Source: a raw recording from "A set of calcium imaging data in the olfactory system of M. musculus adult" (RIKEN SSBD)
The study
In vivo two-photon GCaMP imaging of the adult mouse olfactory system (sensory neurons, their axon terminals in glomeruli, mitral/tufted cells), comparing activity under different nasal airflows and during odors at several dilutions. This is one recording of many, not chosen for what it shows.

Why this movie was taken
It is a continuous-airflow trial with octylamine 1:100; the series also has periodic-airflow trials (one artificial sniff per 0.6 s). Airflow, odor and dilution are inferred from file labels; the odor itself may be pulsed. The signal is thought to come from mitral/tufted cell dendrites in glomeruli (inferred); GCaMP variant not recorded. Both panels show the same 509 x 24 µm strip, 0.66 µm per pixel. Top: gray fluorescence, lightly smoothed. Bottom: dF/F against the 47-52 s mean, 4 µm blur: black no change, red +30%, yellow +80%, white +150% or more, blue -25%, cyan -50%. 207 frames, 0.106 s apart, each the mean of 3 scans, cover 47.0-68.8 s of a 76 s recording. Stimulus times are not recorded; onset near 54 s is inferred from signals in sampled trials of the series. No motion or bleaching correction; detector offset not subtracted.

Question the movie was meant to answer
Does fluorescence along the strip change around the odor period under continuous airflow, and if so where, when, in which direction and for how long?

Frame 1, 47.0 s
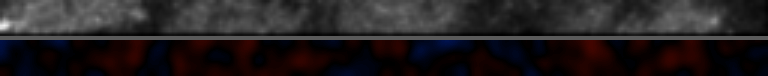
The strip most likely crosses a row of olfactory bulb glomeruli, the neuropil balls where sensory axons carrying one type of odorant receptor contact the apical dendritic tufts of mitral and tufted cells. GCaMP is thought to sit in those tufts, filling about four brighter patches, each roughly 85-120 µm long and so about glomerulus-sized, with dimmer gaps that probably hold periglomerular cell bodies and other unlabelled tissue.

In such circuits, receptor binding makes sensory neurons fire and release glutamate. Mitral and tufted cells depolarise, calcium enters their tufts, and GCaMP brightens. Periglomerular and short-axon cells inhibit both the sensory terminals and the tufts, so a glomerulus can also fall below its resting level. Sensory neurons are known to respond to airflow pressure as well, and steady flow removes the sniff rhythm that normally times the input. The trial therefore asks which glomeruli octylamine, an amine, excites or suppresses, and whether the response lasts.

At present the tufts are near rest, several seconds before the inferred odor onset. Fluorescence departs from the baseline mean only weakly, in small patches of both signs. The slight rises over several glomeruli could be spontaneous activity, noise or slow drift; one frame cannot separate these.

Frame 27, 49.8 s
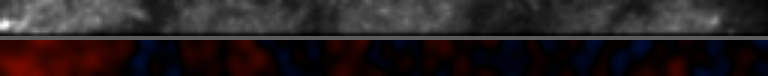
The tufts are not silent before the inferred odor onset: calcium at rest fluctuates glomerulus by glomerulus. The left-end glomerulus swings most. It dips about 10% at 48.2-48.4 s, is about 8% above its mean at 48.6 s, dips about 10% again at 48.9 s, returns close to its mean by 49.2 s and is now about 8% above it. Its whole visible width moves together and the change stops near its edge, as expected if tufts sharing one set of sensory axons rise together. The glomerulus near the opposite end brightened by about 10% in its far part at 48.3 s, while the left one was low, and is near its mean now. The middle glomeruli barely move.

Such whole-glomerulus, out-of-step changes fit spontaneous activity better than pixel noise or a uniform drift, and the tissue shows no matching sideways movement. Airflow-driven sensory input is a good candidate source: in the periodic-airflow trials of this series the same glomerulus follows each artificial sniff by roughly 20%. Local bursting is another. The dips need not be inhibition, because the reference mean includes the active moments. An odor response must exceed or outlast these swings.

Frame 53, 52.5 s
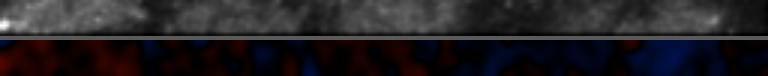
The tufts are still fluctuating about rest, with no sustained response before the inferred odor onset. In the left-end glomerulus, the 8% rise of 49.8 s has gone within 0.2 s. The tufts then swing between about 5% below and 7% above their mean with no steady rhythm, and are about 4% above it now. Brief bursts of calcium entry could end this quickly if the GCaMP variant is a fast one.

The glomerulus near the opposite end was about 7% above its mean in its far part at 50.9 s. It has since flickered a few percent either side, and is about 4% below now. That is within its own resting range and does not persist from frame to frame, so it is no sign of inhibition or of a pause in input.

With the airflow presumably steady, the lack of a regular beat matters. In the periodic-airflow trials the left-end and third glomeruli already rise and fall by 20-25% with every 0.6 s sniff before any odor, so their irregular, small swings here support the continuous-airflow label.

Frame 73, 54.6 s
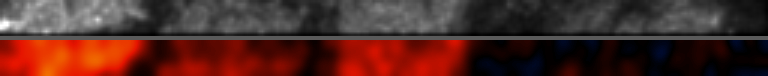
Three of the four glomeruli switch on together, the first change to exceed the resting swings. At 54.5 s every glomerulus is near its mean; one 0.1 s frame later calcium is about 37% above baseline in the left-end glomerulus, about 22% in the third and about 14% in the second, while the glomerulus near the opposite end is still at its mean. The rises stop at glomerular borders and have not reached the fourth, so odor-driven input fits better than a focus shift or general brightening. The timing matches the inferred onset. Octylamine probably activates receptors feeding these glomeruli at slightly different times or rates, and sensory glutamate then drives calcium into their tufts. A repeat of this trial shows the same three glomeruli leading the fourth, so the order is not chance.

Just beforehand, at 53.8-54.2 s, the left-end glomerulus twice sat 7-8% below its mean, and the second dipped about 5%. These dips are about as small as those at rest and are absent from the repeat trial, so they give no good evidence of early inhibition.

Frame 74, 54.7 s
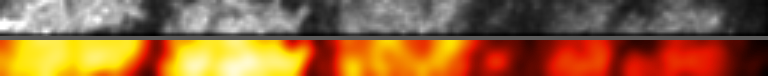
Calcium now rises in all four glomeruli, and fast. Within one 0.1 s frame the tufts of the second glomerulus go from about 14% to roughly 105% above baseline, overtaking the left-end one, which reaches about 90%. The third climbs to around 60%. The glomerulus near the opposite end, at its mean a moment ago, rises about 30%: it is recruited one frame later than the others and is weaker so far.

Dimmer gaps between the glomeruli rise much less, perhaps partly through out-of-focus light, so a shared brightness or focus change is unlikely. With no sniff to time the input, the arriving odor front probably synchronises the sensory axons. Early start and large size do not go together: the second glomerulus began weakly yet now leads. Its receptors may need more odor before they fire, or its larger sensory drive may simply have started a few hundredths of a second later; the frames are too far apart to separate these.

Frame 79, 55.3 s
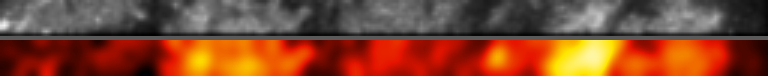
The four glomeruli fire a brief, staggered burst instead of holding a plateau. The third peaks first, near 60% at 54.7 s, then settles at about 25-35%. The left-end one reaches nearly 100% at 54.8 s and falls to about 15% by 55.3 s. The second peaks around 140% at 54.8-54.9 s and is now near 50%. The fourth, last to start, reaches about 150% or more at 54.9 s.

Such quick decay implies a fast sensor and a sharp drop in calcium entry. Apart from the third, the glomeruli decline in nearly the order they rose, about 0.1 s apart at most, so one shared ending with a fixed delay for each glomerulus explains the stagger well: most simply a short odor pulse. Periglomerular inhibition of tufts and sensory terminals, or the end of a dendritic burst, could sharpen it. The third turns down while the others are still climbing, so it alone needs something more, such as inhibition or brief receptor activation.

The fourth may be two glomeruli, since the part nearer the third stays near 95% while the far part drops to about 50%, across a dim divide. A small process beside it, possibly a dendrite, follows the same course.

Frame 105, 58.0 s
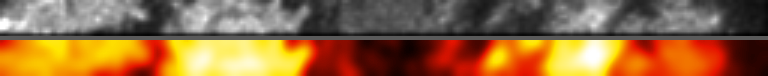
The glomeruli fire a regular train of bursts, one every 0.6 s, so the decline by 55.3 s was the first trough. The left-end and second glomeruli peak again at about 55.5, 56.1, 56.7, 57.3 and 57.9 s, each time falling to about 10-30% and 40-55% above baseline in between; both parts of the fourth follow with a lag of up to 0.1 s. The bursts shrink unequally. The left-end peak slips from about 100% to 85%, the second from 140% to 120%, the fourth's nearer part from about 150% to 120%, but its far part from about 145% to under 50%. Receptor adaptation, depression or building inhibition could cause this, and the far part is most affected.

The third does the opposite: it dips to about 10-20% at each of its neighbours' peaks and recovers to about 25-40% between. Lateral inhibition through short-axon and periglomerular cells could do this, but so could sensory input that falls with each odor pulse. Its opposite sign makes uniform drift unlikely.

The rhythm was absent before odor, and a repeat trial has the same period. That fits an odor pulsed every 0.6 s in steady airflow better than free-running breathing, which in anaesthetised rodents is about 2-4 Hz [PMC7378796].

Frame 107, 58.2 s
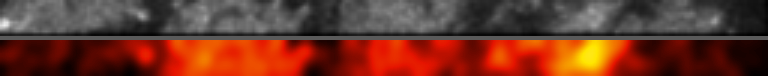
The burst collapses within 0.2 s, on the same 0.6 s schedule, and the third glomerulus again does the opposite. From 58.0 to 58.2 s, calcium in the left-end glomerulus falls from about 65% to under 10% above baseline, and in the second from roughly 110% to 40%. The third rises from about 10% to 27%, starting in the same 0.1 s frame as its neighbours' fall. Release from lateral inhibition could explain this, but so could sensory input that recovers as each odor pulse ends. In the mouse bulb, suppressed mitral/tufted calcium was nearly always matched by reduced glutamate input [PMC8059884], so the second is at least as likely.

The tufts keep their positions while changes of both signs follow glomerular borders, arguing against sideways movement. So steep a fall implies a fast sensor and an abrupt end to calcium entry, as expected when a synchronising odor pulse passes.

The fourth's far part nears baseline while the part closer to the third stays near 65%, supporting two separate glomeruli.

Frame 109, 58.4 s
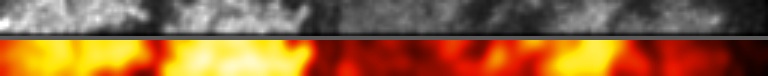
The first two glomeruli fire again on schedule after the trough at 58.2 s. Within 0.2 s, calcium climbs from under 10% to about 40% and then 75% above baseline in the left-end glomerulus, and from 40% to about 60% and then 110% in the second. The half-way point of this rise comes about 0.6 s after that of the previous burst, so the rhythm stays near 1.7 cycles per second.

The fourth glomerulus lags: neither part has risen by 58.3 s, but by 58.4 s both have, the nearer to about 85% and the far part only to about 25%. It also started last at odor onset, which points to a fixed order set by sensory latency or input strength. The third sinks from about 27% to 19% as its neighbours rise, as on each earlier cycle, fitting lateral inhibition or a sensory input that each odor pulse reduces.

Breathing movement is an unlikely cause: the tissue hardly shifts sideways, and no such rhythm was present before the odor. A pacemaker arising within the bulb would have to start with the odor and match the 0.6 s artificial sniff of the series by chance, so odor pulses remain the simplest source.

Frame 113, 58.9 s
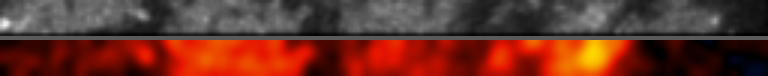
The glomeruli complete another burst, and they shut down in nearly the order they switched on. The left-end glomerulus holds near 75-80% above baseline until 58.5 s, then drops to about 10%. The second peaks near 120% at 58.5 s and falls to under 40%. The fourth's part nearer the third stays near 115% until 58.6 s and is still around 55%, whereas its far part peaks at only 40% at 58.5 s and is back near baseline, further support for two glomeruli. That peak is less than a third of its first, while the other glomeruli have lost about a quarter or less, so adaptation or inhibition builds far more strongly there.

The third falls to about 12% at 58.5 s, then rebounds to nearly 30% by 58.7 s. Its low point sits within one 0.1 s frame of both the second and the fourth glomerulus's peak, so this timing cannot say which neighbour would inhibit it. It does not drop below rest, so a pulse-by-pulse dip in a steady, airflow-driven sensory input remains possible.

Successive peaks are still about 0.6 s apart.

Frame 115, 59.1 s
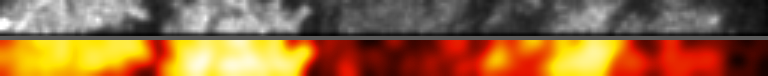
The first two glomeruli start another burst, and the order of recruitment repeats. By 59.0 s, calcium has jumped from about 10% to 57% above baseline in the left-end glomerulus and from under 40% to about 80% in the second. The two now reach roughly 80% and 115%. The fourth's part nearer the third barely changes until 59.0 s, then climbs to about 100%, while its far part rises from near baseline to about 30%. Odor onset and the 58.4 s burst showed the same lag, so it probably reflects input strength, receptor latency or local circuitry.

The third sinks from nearly 30% at 58.7 s to about 15% now, as on every cycle. Its main fall coincides with the fourth's climb as much as with the first two, so any lateral inhibition cannot be assigned to one neighbour, and a sensory input that dips with each odor pulse fits as well.

The burst begins about 0.6 s after the last, matching the artificial sniff of the series. That does not contradict steady airflow: the airflow-sensitive first and third glomeruli showed no such beat before the odor, so the odor, not the airflow, is probably what pulses.

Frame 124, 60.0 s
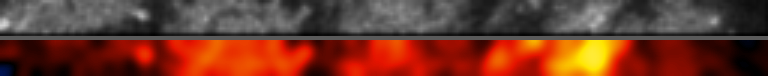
The glomeruli keep firing bursts at a steady pace. A burst ends by 59.4-59.5 s, another peaks near 59.7 s and has largely ended by 60.0 s. The left-end glomerulus goes from about 80% above baseline to 15%, back to 77%, then under 10%, and the second from about 115% to 45%, 120% and 40%. The early shrinking of the bursts has stopped, and the fourth even regains some: its nearer part goes from about 120% to 130% and its far part from 40% to 55%. Adaptation has therefore levelled off, and inhibition may be easing there.

Peaks near 58.5, 59.1 and 59.7 s keep the period at 0.6 s, as expected if odor pulses pace the input.

The order repeats: at 59.5 s the left-end tufts begin to brighten while both parts of the fourth still decline. The third mirrors its neighbours, about 30% at 59.4 s, 10-12% at 59.7-59.8 s and 26% again. It recovers by 59.9 s while the fourth's nearer part is still above 100%, so that neighbour's activity alone does not set its level; a short dip in its own sensory input would also fit.

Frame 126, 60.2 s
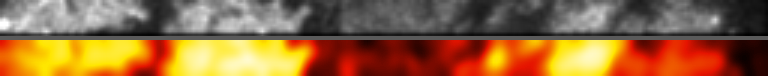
The glomeruli start another burst on the same 0.6 s schedule, the tenth since odor onset: the left-end and second glomeruli begin to brighten by 60.1 s. From 60.0 to 60.2 s, calcium climbs from about 10% to 40% and then 75% above baseline in the left-end tufts, and from about 40% to 60% and then 110% in the second. Both parts of the fourth wait one frame, then rise together, the nearer from about 70% to 107% and the far part from about 15% to 37%. Timing and order have barely changed since onset, so an external clock, most simply regularly pulsed odor, fits best.

The third falls from about 26% to 20% and then 16%, already dropping while the fourth is flat, which points to the first two glomeruli or to the odor pulse itself. At odor onset it rose with them and turned down first. That could be shared excitation cut short by inhibition, or a steady excitation of its own from which each odor pulse subtracts; calcium in tufts alone cannot separate these.

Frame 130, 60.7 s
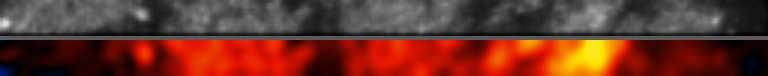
The glomeruli finish another burst on schedule, peaking near 60.3 s, about 0.6 s after the last peak, and they shut down in the usual order. The left-end tufts fall from about 75% above baseline to 55% at 60.4 s and near baseline now. The second goes from roughly 115% to 30%. The fourth's nearer part peaks around 130%, stays close to that at 60.4 s and is still near 70%, while its far part goes from about 50% to 13%. Left-end calcium therefore clears each cycle, while the second and the nearer fourth keep a raised floor, probably from slower decay or continuing input.

The third bottoms at about 8% at 60.3 s, then jumps from 17% to 31% between 60.4 and 60.5 s and levels off. So quick a rise needs active calcium entry: lifted inhibition alone would not suffice without excitation underneath. A tonic drive is therefore likely, perhaps airflow or lingering odor, which either inhibition or reduced sensory input interrupts during each burst.

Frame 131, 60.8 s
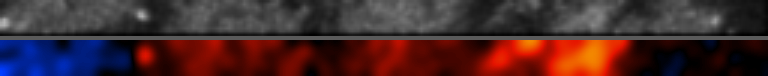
The glomeruli miss a beat. On the 0.6 s schedule the first two should have begun an eleventh burst near 60.7 s, but their tufts lose more calcium instead. The left-end glomerulus falls within 0.1 s from about 5% above baseline to 12% below it, as deep as the deepest dips at rest. The second drops from roughly 30% to 12% above baseline, the fourth's nearer part from about 70% to 45%, and its far part returns to rest.

The third now falls with its neighbours, from about 26% to 13%. Lifted inhibition would not lower it, so excitation has probably faded everywhere, most simply because the odor has ended: a repeat of this trial also stops after exactly ten bursts, although it started about 0.15 s earlier. The left-end undershoot could be inhibition outlasting its input, or loss of the ongoing activity included in the baseline. A slight focus shift could add to so shared a drop, but the small process bordering that glomerulus stays raised, so shared dimming alone is unlikely.

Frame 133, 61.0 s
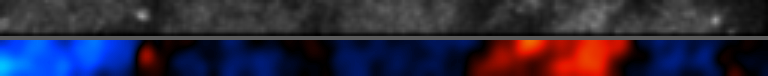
Calcium in most of the strip now sinks below rest. The burst due to peak near 60.9 s never comes, so odor drive has probably ended. The second and third glomeruli fall together, from about 12% above baseline to near zero at 60.9 s and 6% below it now. The left-end tufts go from about 12% to 28% below, well beyond any resting dip, and the fourth's far part to about 9% below.

Such depth means the tufts held calcium from ongoing activity at rest, and that activity has now paused. Some of it is probably airflow-driven, since in the periodic-airflow trials the left-end and third glomeruli follow every sniff. Inhibition outlasting the odor could silence it, as could a pause in sensory firing after strong activation; GCaMP cannot separate these.

The fourth's nearer part resists, slipping only from about 45% to 30%, so its calcium clears more slowly or some drive persists. It and the small process beside the left-end glomerulus stay raised and in place, arguing against sideways movement or uniform dimming.

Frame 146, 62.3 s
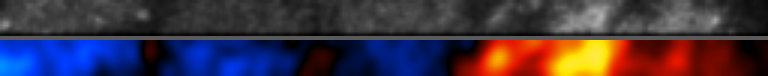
The strip now splits: the first three glomeruli stay below rest while both parts of the fourth regain calcium. The left-end tufts sink to about 38% below rest by 61.5-61.6 s, then recover to about 23% below. The second and third reach about 17% and 14% below at 61.4-61.6 s and recover only slightly.

From 61.1 s the fourth's nearer part climbs steadily from about 30% to 77% above baseline, and its far part from about 9% below to nearly 20% above. A rising signal needs renewed calcium entry, so slow clearance cannot explain it. This could be a rebound after odor offset, lingering or low-affinity sensory input, or release from inhibition by its now quiet neighbours.

The ramp takes over a second and shows no 0.6 s bursts, so whatever paced the odor response no longer paces these tufts; pulsed odor that has stopped would explain that. The opposing, glomerulus-sized changes argue against uniform dimming, and the same split follows the odor in a repeat trial, so a chance tilt in focus is an unlikely cause.

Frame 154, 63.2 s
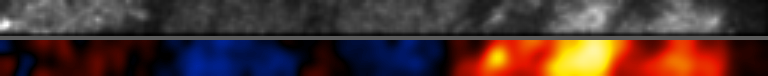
The left-end glomerulus comes out of its suppression, while the second and third lag behind. Its tufts go from about 23% below rest at 62.3 s to 12% below by 62.9 s and about 5% above now, the end of a fairly steady climb that began near 61.6 s. That needs renewed calcium entry, so ongoing sensory or local drive has probably resumed. The second is still about 9% below rest and the third about 6% below, both recovering slowly, so the pause ends glomerulus by glomerulus. The left-end tufts fell deepest yet recover first, so depth does not set duration.

The fourth keeps gaining calcium without 0.6 s bursts: its nearer part climbs from about 77% to 94% above baseline and begins to level off, while its far part doubles from about 20% to 40%. Prolonged excitation or a rebound fits both. Both ends of the strip rise faster than the middle, which a simple focus tilt would not produce, weakening that concern.

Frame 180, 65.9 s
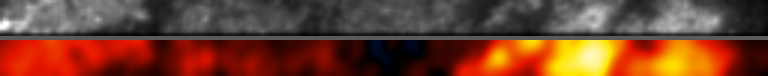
The suppression lifts across the first three glomeruli, and the left-end one overshoots. Its tufts hover between rest and about 7% above baseline until 63.6 s, climb to about 25% by 64.6 s and hold around 22-33%, larger and longer than the resting swings. The second climbs gradually from about 9% below rest to 15% above, crossing baseline near 64.1 s, and the third only returns to rest. Ongoing sensory drive is probably returning, with a rebound possible in the left-end tufts.

The fourth's nearer part holds near 95-105%, while its far part gains from about 40% to 60%. It keeps its calcium as its neighbours recover, which weakens the idea that their silence released it. Lingering sensory input fits better: in periodic-airflow trials the same glomeruli also ramp up after the odor, and there the ramp rises and falls by 20-25% with every sniff, several times more than before the odor. Neither part bursts here, as expected in steady airflow. A focus change would not make tufts more sensitive to sniffs, and the repeat trial shows the same recovery, so it is unlikely to be the main cause.

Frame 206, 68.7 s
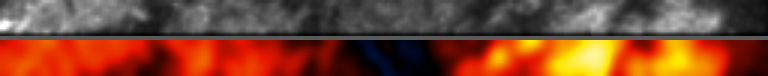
The strip settles into a new, uneven steady state, and only the second glomerulus still changes clearly. Its tufts gain calcium slowly, from about 16% to 31% above baseline, so it now overshoots as the left-end one did earlier. The left-end tufts drift from about 30% to 35-38%, and the third stays at rest. Recovery therefore differs by glomerulus, perhaps through different returning sensory drive or local inhibition.

The fourth holds its calcium about 8 s after the bursts stopped, with the nearer part near 95-100% and the far part near 60-65%. Earlier bursts cleared within a fraction of a second, so slow sensor decay cannot explain this; lasting sensory input or sustained local excitation probably maintains it. A focus shift is unlikely: a repeat trial builds the same plateau in the same glomeruli, the tissue has moved sideways by only about 0.2 µm, and the tuft texture matches that at rest. The movie ends before showing whether these levels return to rest.

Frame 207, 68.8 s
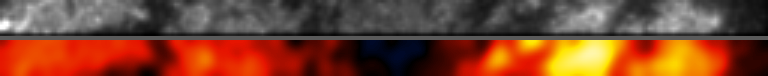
The glomeruli do not visibly change in this last 0.1 s. The left-end and second glomeruli stay roughly 30-35% above baseline, the third stays at rest, and both parts of the fourth keep their high calcium. The dim tissue beyond the fourth flickers slightly, which is expected where little GCaMP makes dF/F noisy.

One steady frame adds little, but odor bursts moved these tufts by tens of percent in the same time, so no burst is under way. The strip therefore ends with three behaviours left by one stimulus: overshoot in the first two glomeruli, return to rest in the third, and a lasting plateau in the fourth. Different sensory input and local inhibition probably produce them. The same three outcomes close a repeat of the trial, so they belong to the glomeruli and not to a chance focus shift; whether lingering odor or local excitation holds the plateau stays open.

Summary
The strip probably crosses four or five glomeruli, where olfactory sensory axons excite mitral/tufted cell tufts and local interneurons can inhibit both. Calcium entry brightens GCaMP. At rest (47-54.5 s) the glomeruli fluctuated separately, by up to about 10%, with no steady rhythm. Calcium rose in the first three glomeruli at 54.6 s and in the fourth by 54.7 s, then reached about 100-150% or more everywhere except the third (about 60%). The response was a train of ten bursts, one every 0.6 s. The left-end and second glomeruli lost only about a fifth of their burst size, but the fourth's far part fell from about 145% to 40-55%. The fourth lagged the left-end one by up to 0.1 s on every cycle, and after its first peak the third moved in the opposite direction. The burst due near 60.7 s failed, and by 61.0 s the first three glomeruli and the fourth's far part were below rest, the left-end one reaching about 38% below at 61.5 s. They recovered at different times: the first two overshot by about 30-35% and the third returned to rest. From 61.1 s the fourth climbed to a plateau (about 95-105% near part, 60-65% far part) that lasted to the end.

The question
Largely answered. Fluorescence clearly changes around the inferred odor period, with glomerulus-specific direction and duration. All glomeruli rise by 54.7 s and burst until about 60.5 s, with the third only weakly raised. Suppression follows, lasting about 2.4 s in the left-end glomerulus, 3-3.5 s in the second and third, and about half a second in the fourth's far part. The fourth, and a smaller overshoot in the first two, remain raised at 68.8 s. A repeat trial shows the same ten bursts, suppression and plateau, so neither chance nor a stray focus shift explains them. The continuous-airflow label holds up: in the periodic trials the left-end and third glomeruli follow each sniff before the odor by 20-25%, and here they do not. The 0.6 s rhythm starts and stops with the odor response, so the odor itself was probably pulsed. Without stimulus times or a no-odor trial, octylamine cannot be proven as the cause, and the unsubtracted detector offset makes percentages uncertain.

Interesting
1. The glomeruli probably follow each odor pulse with a fixed delay but adapt unequally, the fourth's far part most. The pattern repeats in a second trial; whether receptors, sensory terminals or local inhibition weaken is not known. Record the valve command and odor concentration, vary the pulse interval, and image sensory terminals beside tufts.

2. The third glomerulus falls as the others rise, cycle after cycle, although it rose with them at onset. This could be lateral inhibition, or octylamine reducing a tonic sensory input; in other recordings tuft suppression nearly always came with less glutamate [PMC8059884]. I am confident of the pattern but unsure of the cause, and its timing does not single out one neighbour. Image glutamate and calcium together there, and block GABA receptors locally.

3. After the bursts stop, the left-end tufts fall well below rest while the fourth glomerulus climbs to a lasting plateau. The first could be inhibition or lost airflow-driven input. For the plateau, lingering sensory input is favoured, because in periodic airflow the same late rise is modulated by every sniff, several times more than before the odor. Measure odor clearance with a photoionisation detector, stop the airflow during the plateau and image past 76 s.

